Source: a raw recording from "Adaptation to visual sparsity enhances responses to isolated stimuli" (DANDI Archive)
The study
The authors image genetically targeted neurons of the motion-vision pathways in the optic lobe of living, head-fixed fruit flies by two-photon microscopy while the fly views light and dark patterns. They ask how these neurons adapt to stimulus sparsity, that is, whether contrast changes are rare and isolated or dense.

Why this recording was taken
It is one of many, covering ON- and OFF-pathway cell types in different flies, and was not chosen for what it shows. Here Tm1 neurons (OFF-pathway medulla cells) express GCaMP6f (brighter = more calcium) in a female, 2-7 days old (w+; R41G07AD_UASGC6f; R74G01DBD_+). Top: fluorescence. Bottom: change from each pixel's clip median (grey none, white brighter, black dimmer). One optical plane; first minute of a 15 min recording, 195 frames, each averaging 4 raw frames at a stated 13 frames/s (about 0.31 s per frame; the file also carries a conflicting rate of 3). Background subtracted, smoothed; alignment jumps undone in 6 raw frames, so remaining whole-image jumps are not neural activity. Bleaching not corrected. Stimulus identity and times, and scale, are not recorded.

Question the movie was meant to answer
Does calcium in Tm1 neurons change during the visual stimulation experiment, and if so where, when and in which direction?

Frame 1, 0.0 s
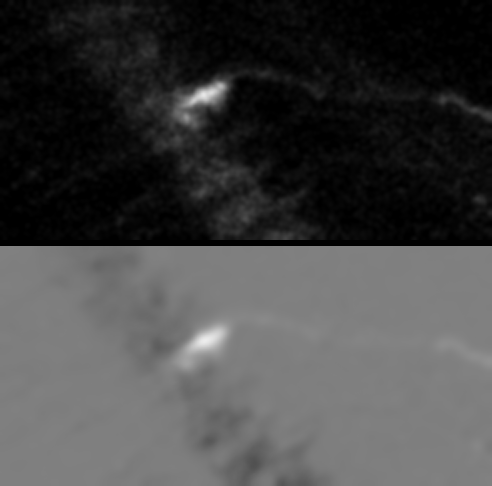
Tm1 neurons carry the OFF half of fly motion vision. From other work, photoreceptors drive lamina L2 cells, which release acetylcholine onto Tm1 dendrites in the medulla. When light falls, Tm1 depolarizes, voltage-gated channels admit calcium, and its terminals in the first lobula layer release acetylcholine onto T5, where OFF direction selectivity arises. Each visual column has one Tm1, so a band of arbors maps visual space. GCaMP6f reports calcium, lagging and smoothing the faster voltage signal; the experiment asks how sparse or dense contrast changes alter these responses.

At the start, the population is in a low-calcium state: a faint, diffuse band, probably neighbouring Tm1 arbors in one neuropil layer, sits below its clip median along most of its length. One compact arbor within the band does the opposite, glowing far above its own median, and a thin neurite leading away from it is also raised. That shared elevation suggests calcium is high throughout one cell, rather than at a single synaptic site. It could be a strongly active Tm1, an unhealthy, calcium-loaded one, or an off-target neuron caught by the driver; which layer this is also remains uncertain. Without stimulus times, I cannot say whether the band is at rest or suppressed by light.

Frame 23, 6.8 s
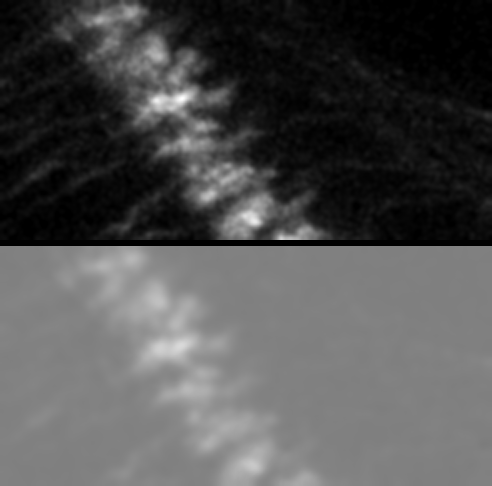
Tm1 calcium now rises and falls along the whole band, as expected if many neighbouring columns receive shared OFF drive, probably dimming over a wide part of visual space. The band leaves its low state by 1.2 s, sinks again through 3.4 s, rises at 4.6 s, falls below its median at 5.5 s and is strongly elevated by 6.8 s. The arbors keep nearly the same places between 5.5 and 6.8 s, so tissue movement is a poor explanation. The fall within about a second fits L2 input waning, calcium being extruded and GCaMP6f releasing it. Columns are not identical: at 3.4 s one arbor stays raised while those toward one end of the band dip.

The first bright arbor and its neurite had lost most of their signal by 1.2 s. This weakens my calcium-loaded-cell suggestion; a brief event in one neuron, either evoked or spontaneous, fits better. Without stimulus times, linking the band's rises to darkening remains inference.

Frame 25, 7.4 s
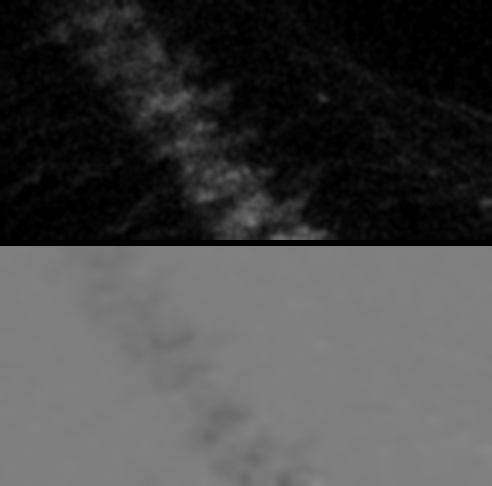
Tm1 arbors shed their calcium quickly and together, which implies that the OFF drive behind the 6.8 s peak was brief and that influx stopped across neighbouring columns at nearly the same time. Most of the fall is over by 7.1 s, when the band is close to its median; by 7.4 s nearly all of it lies slightly below. The clearing is not perfectly even: at 7.1 s arbors toward one end already show patches below median while those toward the other remain a little raised. The thin neurites dim too, so the drop is not confined to the arbors.

A loss this fast is within GCaMP6f's known decay range, so calcium itself probably fell faster still. The dip may mean that brightening reduced L2's transmitter release and closed calcium channels in Tm1, or simply that the median sits above resting level. Arbors stay in place, though a slight focus change could contribute. In other work, such brief Tm1 responses give T5 a sharply timed OFF signal.

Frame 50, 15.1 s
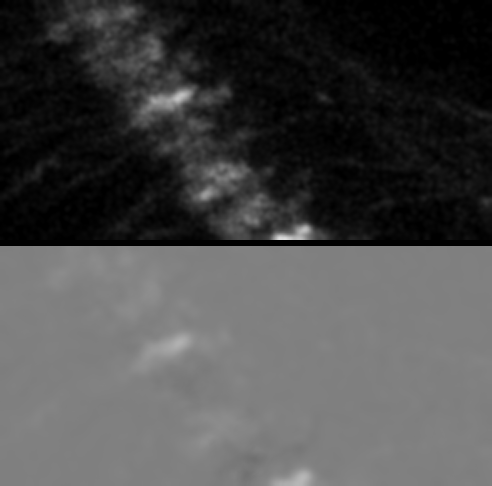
Tm1 calcium now pulses in a steady rhythm. The band rises about every 2 s, cresting near 8.6, 10.8, 12.9 and 14.8 s and sinking well below median between crests, at 9.8, 11.7 and 13.8 s. The rises at 4.6 and 6.8 s fit the same beat. So regular a rise and fall suggests that one repeating, wide-field dimming drives all these columns, though stimulus times are not recorded.

Columns do not respond identically. The endmost arbors at one end rise about 0.3 s later than the rest, and at 15.1 s they and one leading arbor stand out while columns between them sit near or below median. Some delay or column-specific input probably overlays the shared drive. The leading arbor was also among the strongest at 8.6 and 12.6 s, so higher sensor expression or responsiveness may contribute. That cannot be the whole explanation, because at 11.1 s a different small arbor and its attached neurite rise, probably as one cell. Crests after 6.8 s are lower, but without stimulus times that is not evidence of adaptation.

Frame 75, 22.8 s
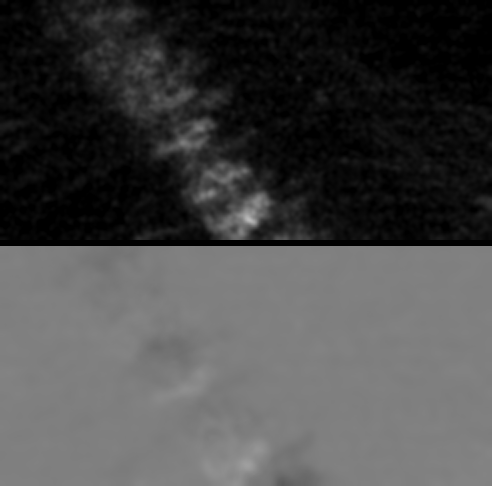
Tm1 columns lose their shared rhythm and begin to move in opposite directions. One more pulse comes on time, the leading arbor cresting at about 16.6 s and the band at 16.9 s, but the next does not. From 17.5 to 20.9 s most columns stay far below median, as if the repeating wide-field dimming has stopped.

During that low, calcium rises in only a few cells. A small arbor toward the other end of the band climbs with its neurite from 17.8 s, and the endmost arbors and the process beside them peak near 18.8 s, more than twice their median. They decline over about two seconds, longer than a pulse, so their input probably lasts or repeats. Local darkening reaching L2 and then these Tm1 cells could produce this, but that is a guess. Fine arbor structure also differs between 17.5 and 20.3 s, so a focus shift may exaggerate the contrast.

Most of the band rises again at 21.5 s, well off the earlier beat. By 22.8 s only a few columns remain raised; the endmost arbor, raised at 21.5 s, is now below median.

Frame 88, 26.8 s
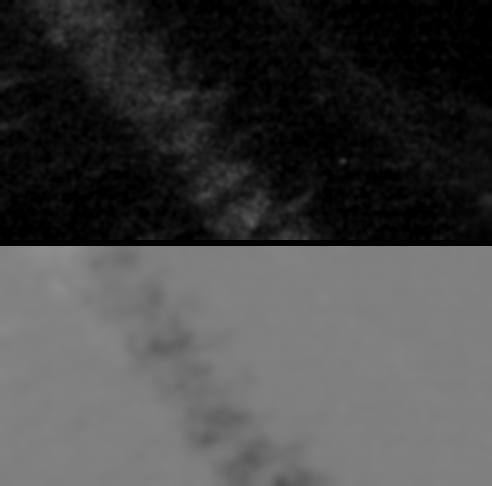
Tm1 columns settle into a shared low-calcium state, and this time it lasts. The few arbors still raised at 22.8 s lose that excess and fall below median by 23.4 s; the leading arbor was already low. From then on calcium makes only small, local recoveries. At 24.9-25.2 s one small arbor beside the leading one rises with its neurite, probably as one Tm1 cell, and another farther along comes close to its median; both have sunk again by 25.5 s. By 26.8 s nearly the whole band is below median.

GCaMP6f decay can explain the first fall but not some three seconds of low signal, so Tm1 calcium influx probably stays weak. The low is no deeper than the troughs between the earlier pulses, so it probably marks cells with little OFF input rather than active suppression. Adaptation is possible but untestable without stimulus times. The small steps up and back down argue against bleaching alone. At 26.8 s, blurred arbor detail and a slight rise at one end of the band may mean a tissue or focus shift, or new input just beginning there.

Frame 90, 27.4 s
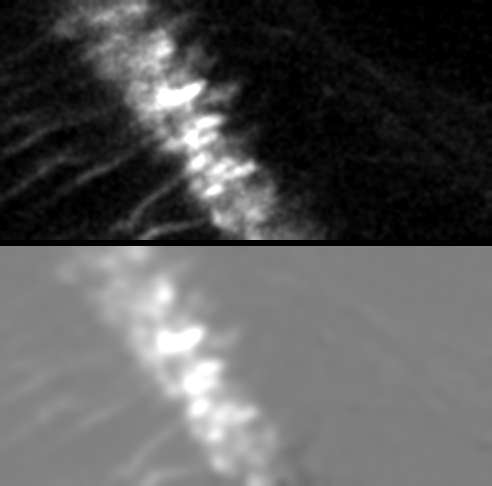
Tm1 calcium rises again, and this time the rise travels along the band, as expected if a dark edge or bar sweeps across visual space and drives columns in turn. At 27.1 s, arbors at one end are well above median with their neurites, while those at the other end remain below. By 27.4 s, the middle and most of the far half are strongly raised, their own neurites have appeared, and the first arbors have begun to fade. Shared elevation in arbors and matching neurites points to calcium entering whole Tm1 cells, column by column.

The sharper arbors at 27.4 s suggest a focus change that may exaggerate the peak, but a shift alone poorly explains this ordered spread. The strong recovery shows that the preceding low reflected weak drive or reversible suppression, not lost responsiveness. Neurites join mainly on one side, perhaps axons entering a terminal layer, though the layer remains unconfirmed.

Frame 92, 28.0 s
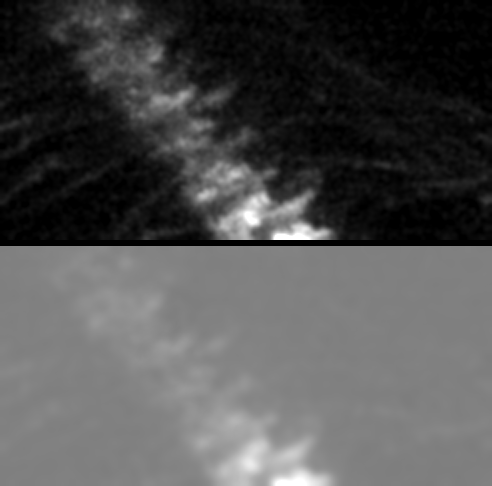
Tm1 activation finishes its passage along the band, strengthening the case for a dark edge or bar moving over successive columns. At 27.7 s, the first half falls toward its median while columns near the far end reach a strong peak. By 28.0 s, most of those are fading too, leaving the endmost arbors highest. The wave takes somewhat under a second from end to end, and each column's rise is brief, so calcium clears soon after the drive moves on. The neurites that brightened at 27.4 s dim as well.

Short processes now also stand out on the side of the band opposite those neurites, in line with individual arbors. They are probably another part of the same Tm1 cells, perhaps a second arbor level. Together with faint fibres beyond them, they weaken my suggestion of a terminal layer entered from one side. Their sharper appearance also suggests a focus change, which may inflate the endmost peak but hardly explains the ordered rise and fall.

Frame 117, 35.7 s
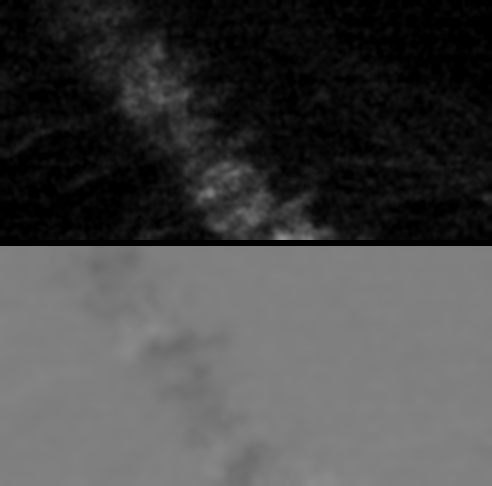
Tm1 calcium now rises in one or a few columns at a time instead of sweeping the whole band, as expected if small or brief dark features reach scattered points in visual space. At 29.2 s a single arbor near the far end is strongly raised while its neighbours are near or below median. The endmost arbor, brighter still at 28.0 s, has already cleared, so slow GCaMP6f decay alone poorly explains the holdout; its own L2 input probably lasted longer or returned.

The same far-end arbor falls to a low by 30.5 s, then flares again at 31.1 s and at 33.8 s, when it reaches nearly twice its median. It therefore keeps its responsiveness. Between these flares, weaker rises appear mid-band at 32.0 s, and at 33.2 s in an arbor of the far half and one in the first half. At 35.1 s the endmost arbor and the short process beside it rise while most columns sink. Repeats in one cell and changes of place without order fit separate local events better than one slowly moving feature. By 35.7 s most columns are low again.

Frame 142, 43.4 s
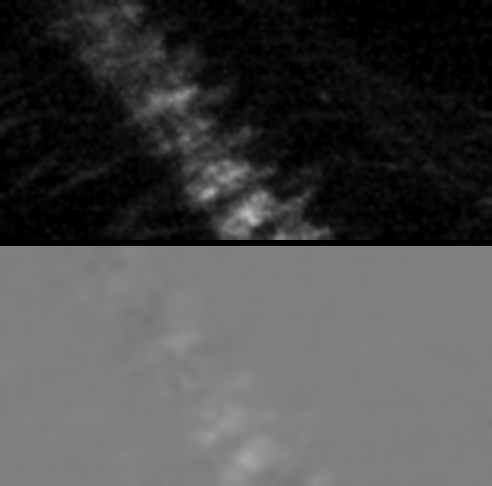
A second wave of Tm1 excitation crosses the band, opposite in direction to the one at 27-28 s. After modest rises in a far-half arbor and the endmost process at 36.9 s, the endmost arbors and that process surge at 37.8 s. The rest of the far half follows at 38.2 s, the middle of the band at 38.5 s and the first end at 38.8 s, and columns ahead of the front stay below median until it arrives. A dark edge or bar moving the other way, driving L2 and then Tm1 in reverse order, would do this; the crossing takes about 0.9 s. Two other Tm1 flies in the dataset show the same reversed passage about half a second later, so the display is a likelier cause than an internal rhythm. The tissue shifts slightly at 38.8-39.1 s, but by far less than one column.

Calcium then stays moderately raised along much of the band, with separate local peaks: the endmost process at 39.7 and 41.2 s, first-half arbors at 41.5 s, and one far-half arbor at 42.8 s, about two and a half times its median. Local OFF input has probably become more frequent. By 43.4 s most columns are near median, with that far-half arbor and its neighbour modestly raised.

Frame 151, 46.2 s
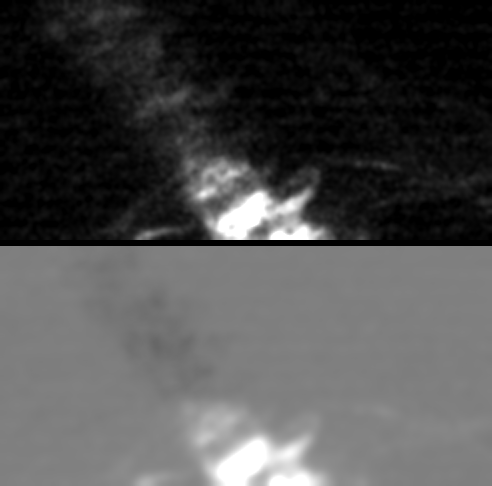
Tm1 excitation enters the band at its far end and starts to move inward, as at 37.8 s. Until then the activity is small and local: one mid-band arbor is raised at 43.7-44.0 s and still at 44.9 s, while the two far-half arbors raised at 43.4 s dip below median, the larger staying low at 45.5 s. At 45.8 s the endmost arbors flare to about three times their median. By 46.2 s that larger arbor and its neighbouring short processes have joined them, among the brightest yet, with a weaker rise next door.

The arbors shift little, so focus cannot easily explain so large and ordered a rise. A dark edge or bar entering this part of visual space is the likeliest cause. The columns ahead are below median, but no lower than in earlier quiet periods, so weak drive suffices. Inhibition remains possible, since GABAergic C2 and C3 cells contact Tm1 [PMC13211874]; brightening is less likely, since Tm1 terminals did not respond to bright bars in other work [PMC8371135].

Thin neurites brighten on both sides of the band, further weakening my terminal-layer suggestion: these may be medulla arbors with fibres continuing past them.

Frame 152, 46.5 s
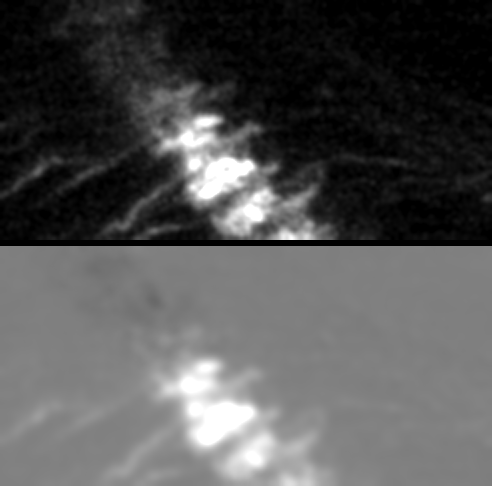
Tm1 excitation moves on to the next columns, from the far end toward the first half, so the flood at 46.2 s is the front of a travelling wave. Within one frame, the arbor that led at 46.2 s and its neighbouring short processes lose part of their calcium, though they stay well above median. The weakly raised arbor next door becomes one of the strongest, and mid-band columns that were near or below median rise sharply. The first half remains low, as if not yet reached.

The order is opposite to the passage at 27-28 s and the same as that at 37.8-38.8 s, which fits a dark edge or bar driving L2, then Tm1, in successive columns. The low signal ahead of it is probably just weak drive, though inhibition is possible.

Several neurites on one side brighten along with the newly active arbors, so calcium probably rises through whole cells. The tissue shifts slightly, which hardly explains the opposite changes in neighbouring columns.

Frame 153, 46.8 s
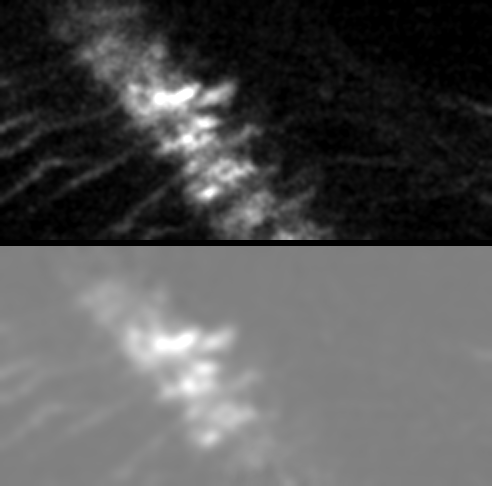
Tm1 excitation reaches the first half of the band, confirming that this is a travelling wave. The columns just ahead of the earlier peak, near or slightly above median at 46.5 s, now hold some of the strongest signal, together with a short process beside them. Those beyond, then low, have risen above median, the last of them only slightly. Any inhibition ahead of the front was therefore weak or quickly overcome.

Behind the front, calcium falls in order: the mid-band arbors stay high, the far-half arbor that shared the peak at 46.5 s has lost much of its signal, and the arbor that led at 46.2 s is close to median. This graded tail fits columns driven in turn, each clearing calcium as GCaMP6f decays, probably after a dark edge or bar has passed.

Neurites follow the same order, those beside the first half brightening while earlier ones dim, so calcium probably rises through whole Tm1 cells. The arbors nearly keep their places, which argues against tissue movement.

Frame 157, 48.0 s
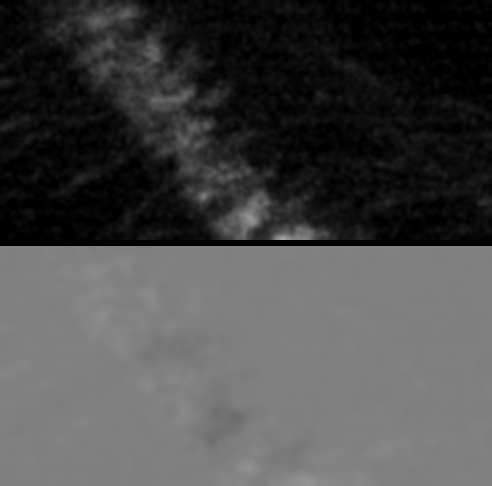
Tm1 excitation reaches the first end of the band, more weakly than it did elsewhere, then ends. At 47.1 s the arbors there are about twice their median, roughly half the excess they showed in the waves at 27.1 and 38.8 s, while the columns that peaked at 46.8 s have lost most of theirs together. The wave's front was therefore ordered, taking about 1.1 s to cross, but its end was more synchronous than my graded-tail account implied. A moving dark edge leaving or fading could cut L2 drive this way. GCaMP6f decay then limits how fast the signal falls.

The arbor that led at 46.2 s rises again at 47.4 s and stands out at 47.7 s, when its nearest neighbours toward mid-band have returned to about median. This suggests renewed local input rather than slow clearance, and shows the cell can respond again within about 1.5 s. No second wave follows: by 48.0 s this arbor is near median, the neurites have dimmed and a few patches farther along are slightly below it. Those small dips may be weak drive, inhibition or slight tissue shift.

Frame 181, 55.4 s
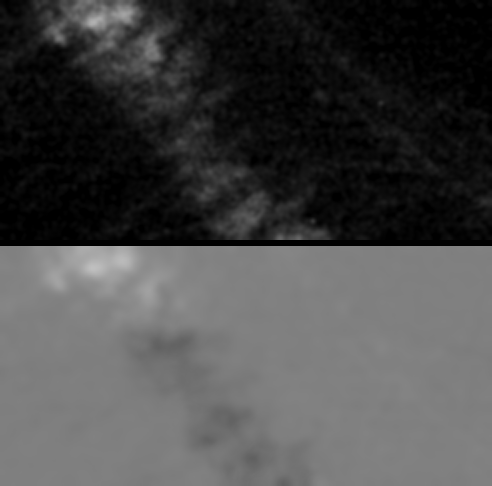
Tm1 columns resume dense, spatially patterned activity, then fall quiet before one end lights up. Most of the band rises together at 48.6-48.9 s, and is only modestly raised by 49.2 s. The far half rises again near 49.8 s; at 50.5 s it is near median while the first end is raised. Nothing here travels in order like the earlier waves, so frequent, separate darkenings fit better.

At 51.7 s the arbor that led at 46.2 s is strongly raised, as are arbors in the first half, while mid-band columns between them stay near median. By 52.9 s that first-half signal has cleared and a mid-band neighbour is raised instead. The leading arbor remains high, then drops below median by 54.2 s, showing that its drive has lapsed.

By 55.1 s the whole band is low. At 55.4 s the first end is strongly excited, probably by OFF input there, while the other columns stay low. They were already low before this excitation began and sit no deeper than in earlier quiet periods, so weak drive explains them without surround inhibition.

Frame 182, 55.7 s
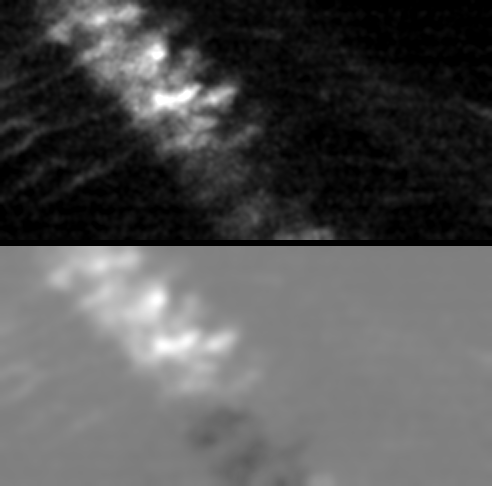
Tm1 excitation spreads from the first end of the band into mid-band columns within one frame, the same direction as the wave at 27-28 s and opposite to those at 37.8-38.8 and 45.8-47.1 s. The arbor next to mid-band that was below median at 55.4 s is now among the strongest, along with the short process beside it, while columns in the far half stay low. What I read as local input at the first end may therefore be the start of a moving dark edge. However, the first-end arbors have not cleared; their signal is as strong or stronger, so a widening dark region or a second, broader darkening fits too.

Neurites on one side brighten with these arbors, so calcium probably rises through whole Tm1 cells. Arbors and neurites also stand out more clearly, as brighter cells would; refocusing could add to this but hardly explains why one half surges while the other stays low. The rapid recovery shows that the dip was reversible.

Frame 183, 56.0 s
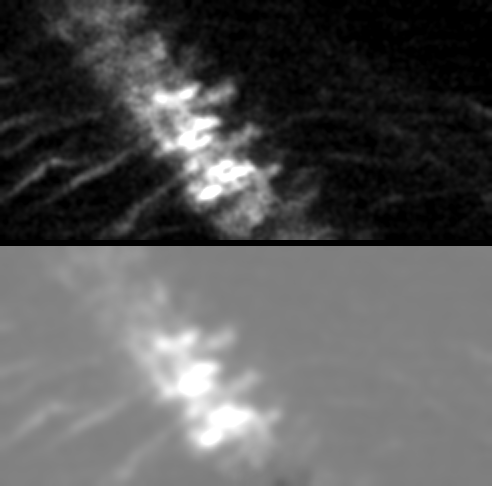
Tm1 excitation moves on into the far half of the band, so this is a travelling wave, running as at 27-28 s and opposite to those at 37.8-38.8 and 45.8-47.1 s. The first-end arbors, strongly raised at 55.7 s, have lost most of that excess, which counts against the widening dark region I left open. The arbor next to mid-band stays high while the short process beside it fades, and the next columns, including far-half arbors that were below median, are now the strongest. Only columns at the very end of the far half remain low, as if not yet reached.

A dark edge or bar probably drives L2, then Tm1, in this order. Strong responses to waves of both directions fit other work in which direction selectivity first appears in T5, from non-selective inputs [PMC6917495].

Neurites beside the newly active arbors brighten too, so calcium probably rises through whole cells. A slight tissue shift poorly explains one end dimming as the other surges.

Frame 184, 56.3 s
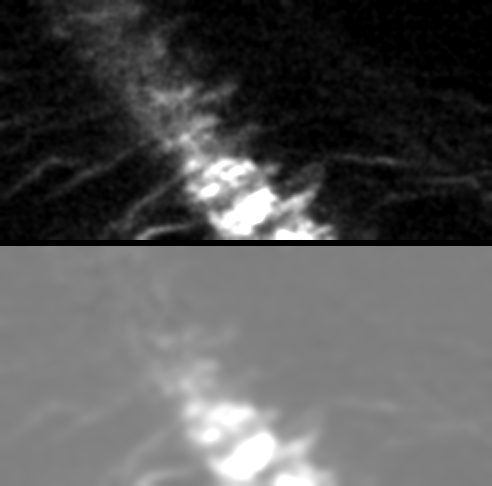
Tm1 excitation reaches the far end of the band, nearing the end of its passage. The far-end arbor, only modestly raised at 56.0 s, and its endmost neighbour, then slightly below median, are now among the most strongly activated, so the low signal ahead of the front was overcome within one frame. Behind it, the first end is back near median and the columns next to mid-band have lost most of their excess, while the far-half arbor between them and the front stays high. This fits L2 drive moving on and calcium clearing column by column.

The front has travelled from the first end to here in about 0.6-0.7 s, a pace like that of the wave at 27-28 s, so the underlying edge or bar probably moves at a similar speed.

A short process and a neurite beside the newly active arbors brighten sharply, and thin fibres on the opposite side rise weakly, so calcium probably increases through whole cells. Persisting arbors nearly keep their places, making tissue movement a poor explanation.

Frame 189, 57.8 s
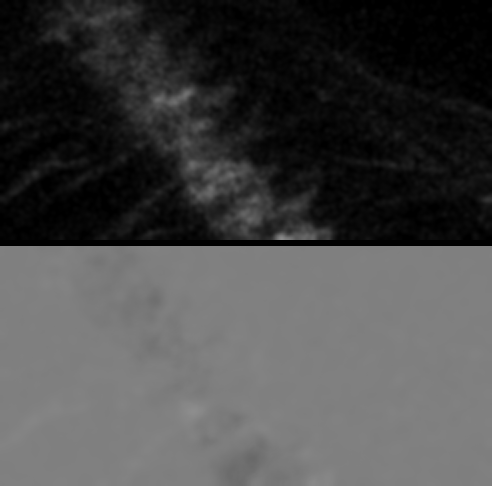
Tm1 columns finish clearing after the wave, again in order: at 56.6 s the far-half arbor nearest mid-band has lost most of its excess, its neighbour is fading, and the endmost columns are at their peak, falling to less than half of it by 56.9 s. The whole crossing, from first end to far end, therefore takes about 0.9 s, within the 0.7-1.1 s of the earlier waves in both directions. Two other Tm1 flies show a wave in this direction within about half a second of this one, which points to the shared display as its source.

Calcium then recovers in that same far-half arbor nearest mid-band, from 56.9 to 57.5 s, while its formerly stronger neighbour stays lower. This probably reflects renewed OFF input to one or a few columns. By 57.5 s a modest rise extends along more of the band.

By 57.8 s the band is near or slightly below median, lowest in the arbor so active at 56.3 s. Lapsed drive probably explains this; inhibition cannot be excluded, and a slight focus change may deepen the dip.

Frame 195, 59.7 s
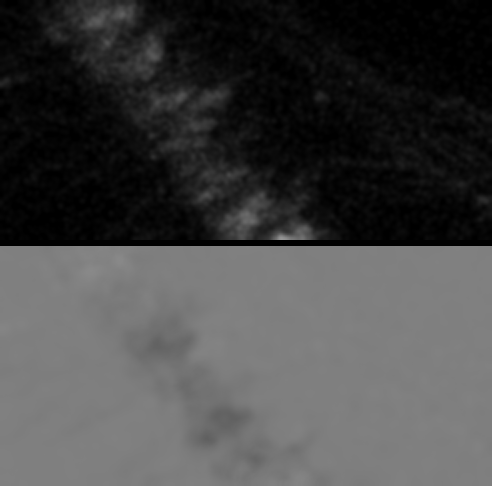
Tm1 calcium sinks into a sustained low along most of the band, so OFF drive to these columns is probably weak or absent after the wave. The fall is largely complete by 58.2 s and deepens slightly by 58.5 s. Mid-band arbors and the far-half arbor nearest them then stay clearly below median to 59.7 s, and the neurites dim. The low persists when arbor detail is distinct at 58.8 s, so a focus shift cannot be its main cause. Holding the low for over a second means reduced calcium influx rather than decay alone. The signal settles about where it did in the earlier quiet periods, so this is probably the level of cells without darkening rather than active inhibition.

Recovery is local. The far-half arbor that was lowest at 57.8 s climbs partway back toward median by 59.4 s, while first-end columns rise modestly above theirs, then lose some of that by 59.7 s. This may be brief, weak OFF input at the first end; no wave follows before the clip ends.

